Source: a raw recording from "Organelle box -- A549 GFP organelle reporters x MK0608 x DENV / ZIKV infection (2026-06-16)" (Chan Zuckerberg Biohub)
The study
Live A549 human lung adenocarcinoma cells carrying one GFP organelle marker and one mCherry virus reporter are imaged with or without dengue or Zika virus, and with the viral replication inhibitor MK-0608 or its solvent DMSO.

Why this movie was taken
It is one of 16 fields of the Zika virus plus DMSO (vehicle) condition with this marker; other wells hold uninfected and drug-treated cells. Nobody chose it for what it shows. Top left: GFP-TOMM20 (mitochondrial outer membrane), maximum projection that may not span the cells' whole depth. Top right: label-free phase, one plane. Bottom left: mCherry pAL17, a ZIKV translocation sensor; from general knowledge, such sensors are anchored in the endoplasmic reticulum and are designed to enter the nucleus when cut by the viral protease. Bottom right: merge, GFP green, mCherry magenta. Spinning-disk confocal, 0.353 µm per pixel, gamma 0.7, fixed contrast; bright parts can saturate. Four frames, at 0, 6, 12 and 18 h after the first; filming began a few hours after virus addition, dose not given. Cells can move, divide or detach unseen between frames. No bleaching, drift or focus correction.

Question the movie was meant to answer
Do the sensor's location, the mitochondria and the cells change over 18 h after Zika virus is added without the drug, and if so, when and in which cells?

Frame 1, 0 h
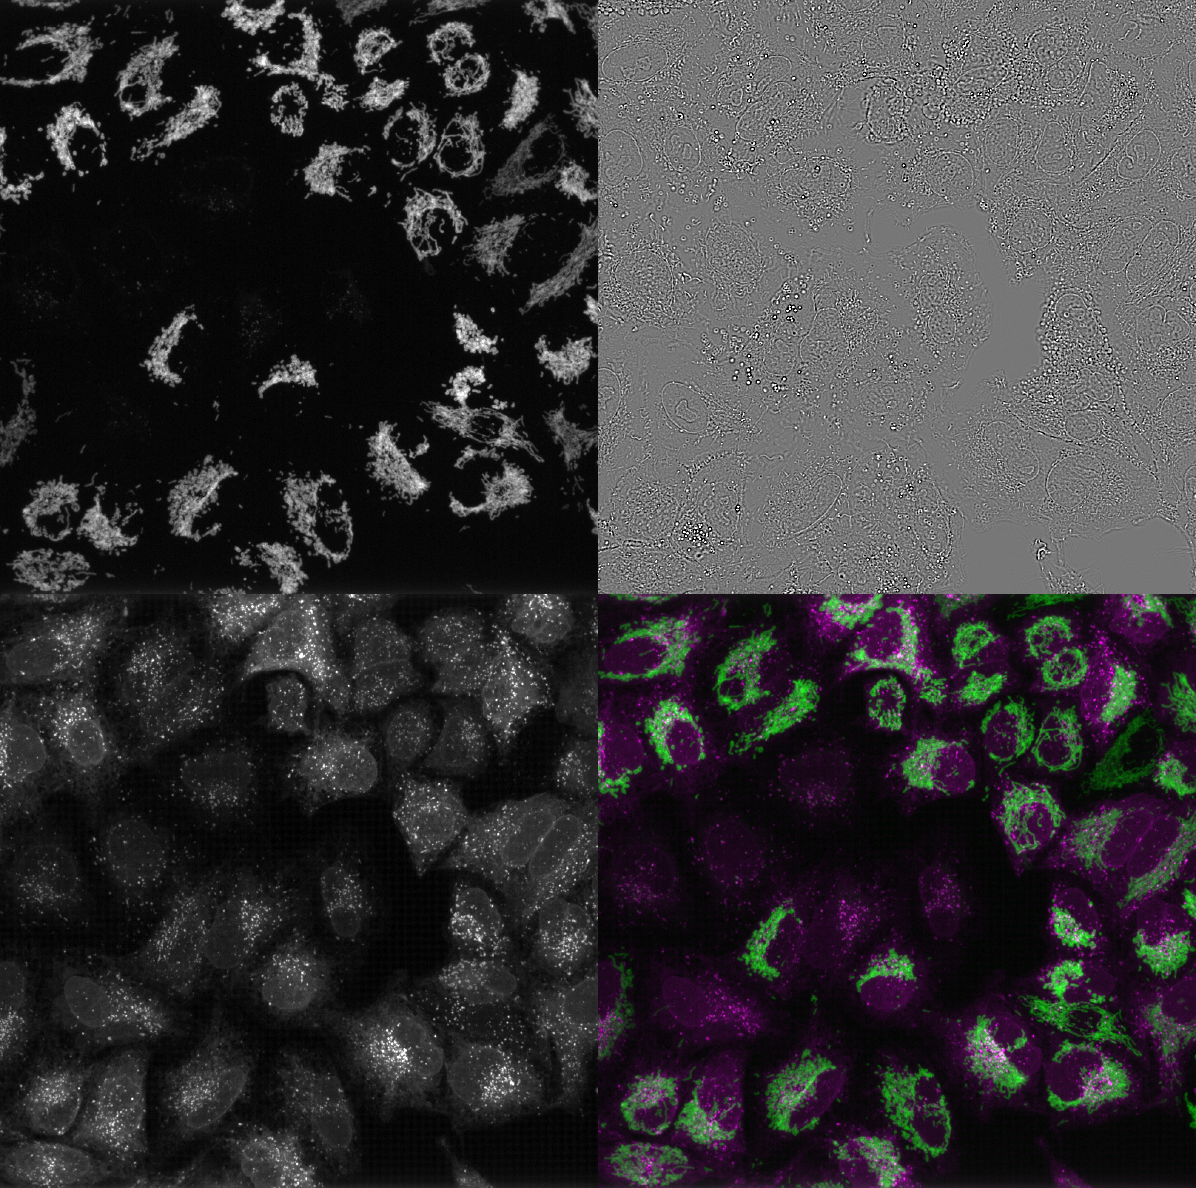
These A549 lung epithelial cells carry two reporters of a possible Zika infection. TOMM20 marks the outer membrane of mitochondria, which normally fuse, divide and travel along microtubules to match energy supply and signalling. The pAL17 sensor should sit on the endoplasmic reticulum, the membrane where flaviviruses translate and replicate their genome; in designs of this kind, the viral NS2B-3 protease cuts the tether and frees mCherry to enter the nucleus. With only vehicle present, replication is not blocked, so the question is which cells make enough protease to move the sensor, and whether mitochondria and cell survival change with it.

At this point the cells look well attached and spread, in a patchy monolayer with open gaps and no widespread rounding. Most cells hold the sensor through the cytoplasm and in bright perinuclear puncta, perhaps lysosomes or aggregates. Many nuclei already show a modest, even signal, but none stands far above its cytoplasm, so this is a baseline rather than clear evidence of cleavage. Mitochondria gather around or to one side of nuclei, as long threads in some cells and short, packed pieces in others. Several central cells express almost no GFP-TOMM20, so their dark mitochondrial channel reflects reporter expression, not mitochondrial loss.

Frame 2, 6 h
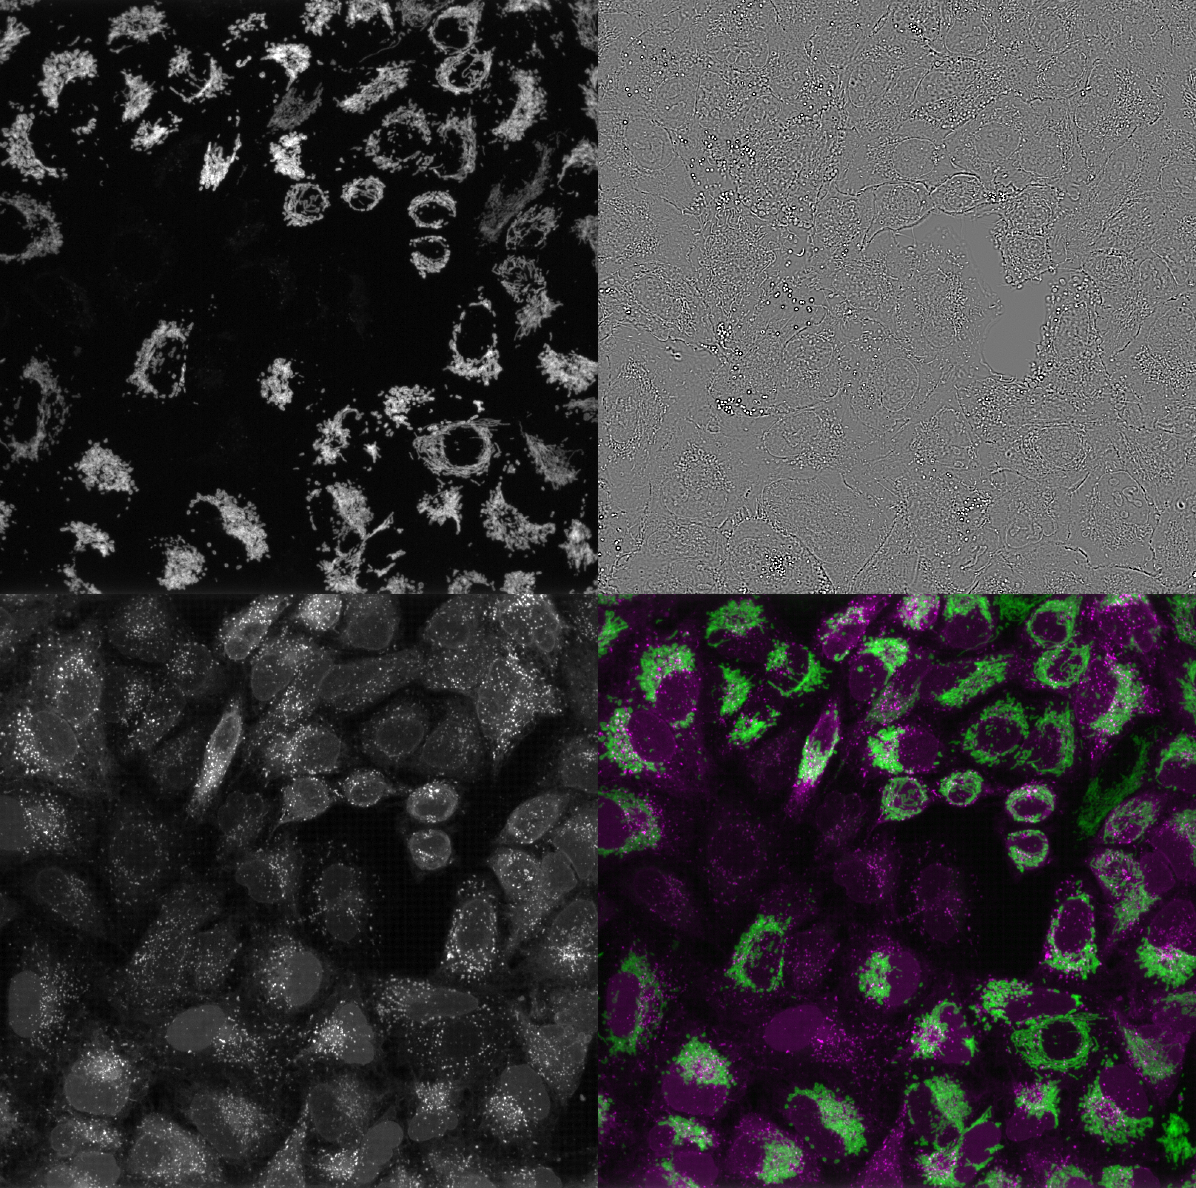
The pAL17 sensor is starting to shift into the nucleus in a subset of cells, the change expected if Zika protease is now cutting it off the ER. Several cells, mostly in the lower half of the field, have smooth nuclei brighter than the surrounding cytoplasm, including one with almost no GFP-TOMM20; many neighbours keep dim nuclei and cytoplasmic puncta. This unevenness probably reflects differences in when cells were infected and how fast they replicate virus, though nuclear thickness and sensor expression also affect brightness and no uninfected control is in view.

The monolayer remains viable: cells have spread or moved into much of the gap. Two pairs of small, rounded cells at its edge, each with a ring of mitochondria, are probably recent daughters, although division itself was not captured. Mitochondria show no common response. Sensor-shifted cells often hold short mitochondria packed beside the nucleus, but that arrangement was already common at 0 h, and other cells keep long threads.

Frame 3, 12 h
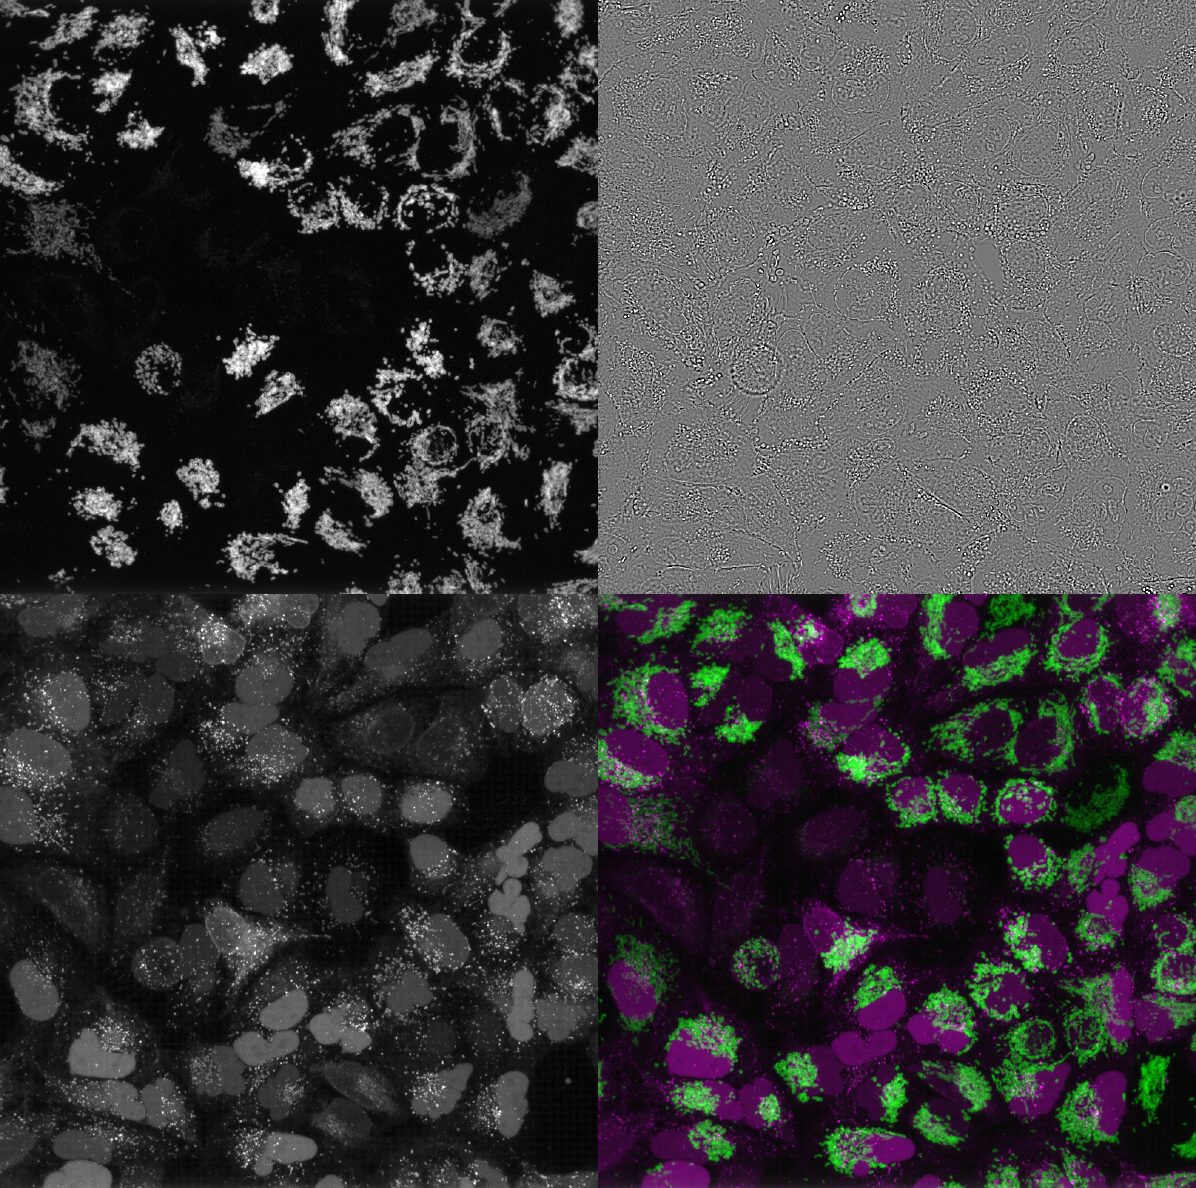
Sensor cleavage has now spread through most of the monolayer, as expected if Zika protease is accumulating unchecked. Many nuclei hold smooth pAL17 signal well above their dimmer cytoplasm, including those of the probable daughters, whose sensor was mainly cytoplasmic at 6 h. Nuclei at more than three times their surroundings rise from about 7 to 19. Two neighbours above the daughters and several other cells, some nearly lacking GFP-TOMM20, still have dim nuclei, so they are uninfected, later in infection, or poor reporters. Perinuclear puncta persist, so that sensor pool is apparently not freed.

Mitochondria are shortening in some cells. The daughters' threads have become short beads, and many sensor-positive cells hold compact clumps beside the nucleus. Of the two sensor-dim neighbours, one keeps threads but the other now has many short pieces, so fragmentation does not simply follow sensor cleavage; post-mitotic remodelling could contribute in the daughters. Several bright nuclei are kidney-shaped or lobed. In other work flaviviruses rearrange microtubules and intermediate filaments around replication organelles or near the nucleus (PMC10766649), which may explain the indentation.

Cells have nearly closed the gap without mass detachment. One has rounded up with scattered mitochondrial pieces, perhaps in mitosis.

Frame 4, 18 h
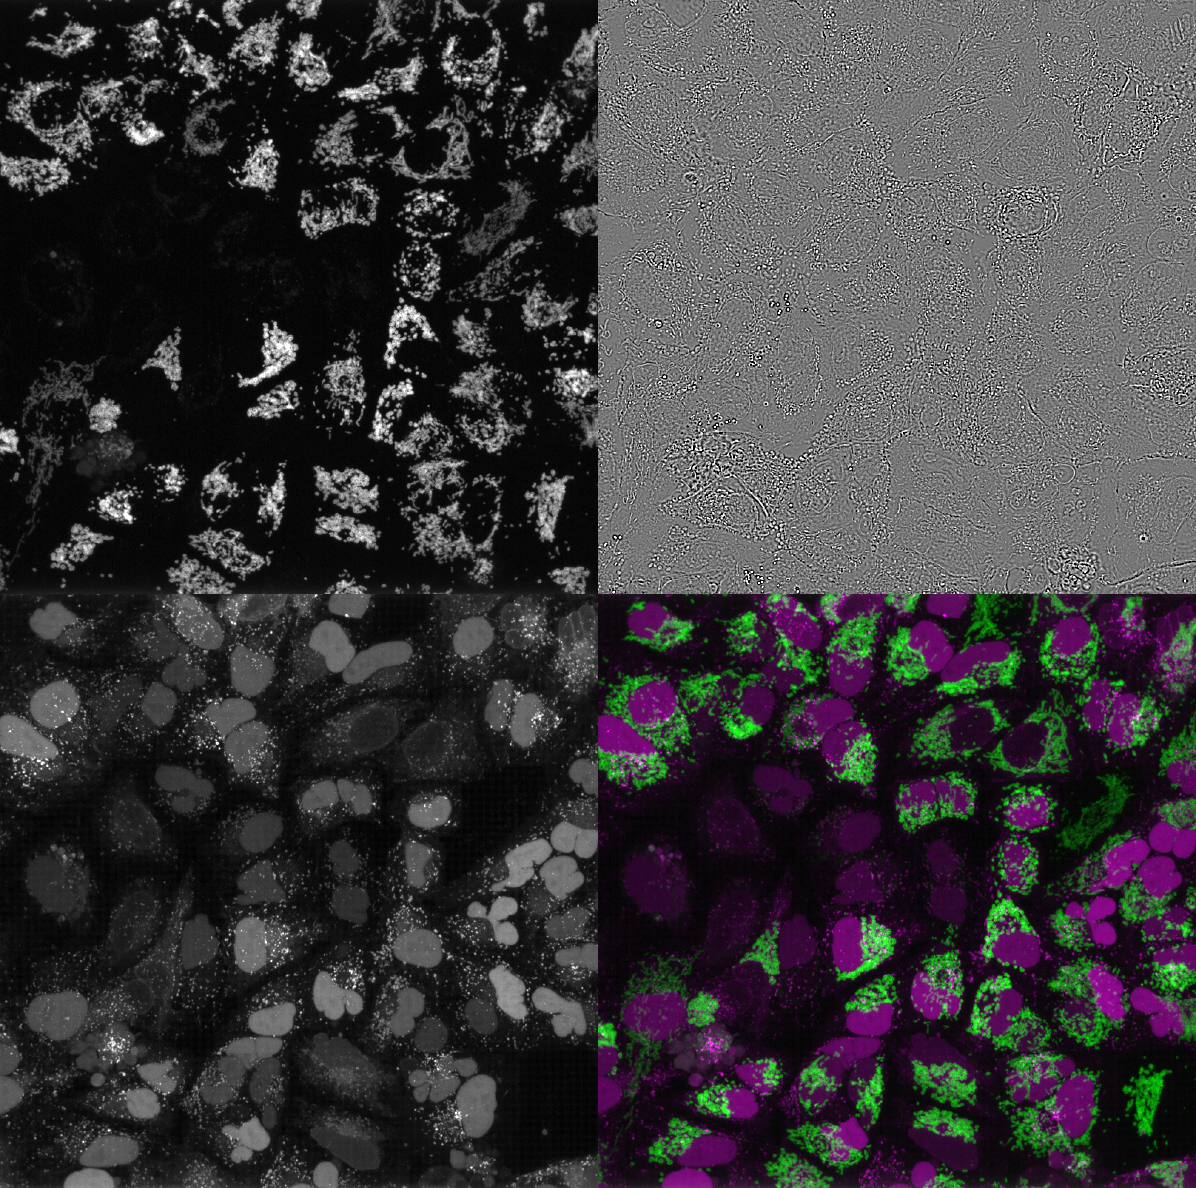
Freed sensor is still building up in nuclei, so protease activity has probably continued since 12 h. About 37 nuclei now exceed three times their surroundings, against 19 before, and the brightest are roughly half as bright again, while the two sensor-dim neighbours stay dim. The gain is uneven: one probable daughter's nucleus brightens by about a third, while three others change little. Nuclear compaction could add to the brightening.

Nuclear lobing deepens, with some nuclei almost segmented. Three probable daughters' nuclei, smoothly rounded at 12 h, are now notched or bilobed, which fits pressure on an existing nucleus better than failed division. Yet cells at the upper right have deeply folded nuclei with little nuclear sensor, so lobing does not require a visible shift.

Near the left edge one cell has broken into rounded bodies with diffuse TOMM20, probably dying, within a patch of coarse, high-contrast phase texture. Similar texture around one probable daughter and elsewhere suggests contraction, but most cells stay attached.

Mitochondria still do not match the sensor cell by cell. One sensor-dim neighbour keeps threads while the other holds mostly short pieces, as do the daughters; a sensor-positive cell at the left edge has long threads, and two dim-nucleus cells near the bottom have short ones. The cause of the death cannot be assigned from this field.

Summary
Zika virus makes its proteins and RNA on ER membranes, and its protease should cut the pAL17 sensor free to enter the nucleus, so nuclear mCherry reports viral protein activity in living cells. At 0 h the sensor was mostly cytoplasmic and punctate, with only modest nuclear signal. Nuclei at more than three times their surroundings numbered about 2, 7, 19 and 37 at 0, 6, 12 and 18 h, so the shift began in a subset by 6 h, was widespread by 12 h and kept strengthening to 18 h. A similar ER-anchored reporter in dengue-infected cells also kept accumulating in nuclei after onset (PMC9640912). Cells kept spreading and nearly closed the gap by 12 h, and probable daughters appeared at 6 h, so early infection did not stop movement or, probably, division. Kidney-shaped and lobed nuclei became conspicuous at 12 h and deeper at 18 h, though a few nuclei were already notched or folded by 6 h. Mitochondria were thread-like or short and packed from the start, with more short pieces later, but not in every cell. At 18 h one cell had broken up and was probably dying, but the monolayer remained largely attached.

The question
For the sensor, yes: a subset of cells at 6 h, most at 12 h, and brighter nuclei still at 18 h. Two uninfected fields never showed more than four such nuclei, and two fields infected with MK-0608 present reached only nine each at 18 h, so the shift is linked to infection and is delayed or reduced, not abolished, by the drug. Two neighbouring cells keep dim nuclei throughout, several others are still dim at 18 h, and a few GFP-positive cells have almost no mCherry, so their infection cannot be scored. For mitochondria, partly: rounded pieces rise from about 27% of mitochondrial objects at 0 h to 35–37% from 6 h on, similarly but later in a second field of this well, while both uninfected fields stay near 27–31%. This suggests modest fragmentation with infection, but sensor state and mitochondrial shape do not match cell by cell, and fields of one well are not independent. Cell changes are lobed nuclei and one probable death, which cannot be assigned to Zika from so few fields. Six-hour gaps hide exact onset.

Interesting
First, many sensor-positive nuclei become lobed, some nearly segmented, with a cluster near the right edge; lobed nuclei also appear in the second infected field and in drug-treated infected cells with bright nuclear sensor. Replication compartments and cytoskeleton may press on them. Failed division is also possible, since the Zika protease can cut septin-2 and kinesin-5 (reviewed in PMC13392929), but three probable daughters' nuclei were rounded at 12 h and notched at 18 h, which favours deformation there. Deeply folded nuclei without a sensor shift show that infection may not be the only cause. Imaging lamin, viral double-stranded RNA and microtubules every few minutes would separate these.

Second, two adjacent cells keep dim nuclei for 18 h while neighbours shift, yet one retains mitochondrial threads and the other gains short pieces. They could be related cells that resist infection, have an early interferon response, or carry a poorly working sensor. I am fairly sure of the pattern, not of the cause; staining viral antigen and an interferon-induced protein in the same cells would test it.

Third, the two pairs of probable daughters all have mainly cytoplasmic sensor at 6 h and nuclear sensor by 12 h, but by 18 h one pair has diverged, one nucleus being clearly brighter than the other. Sisters may inherit similar viral loads, or simply follow the field's general timing. Confidence is low; frequent imaging should compare onset times in sisters with those in unrelated neighbours.

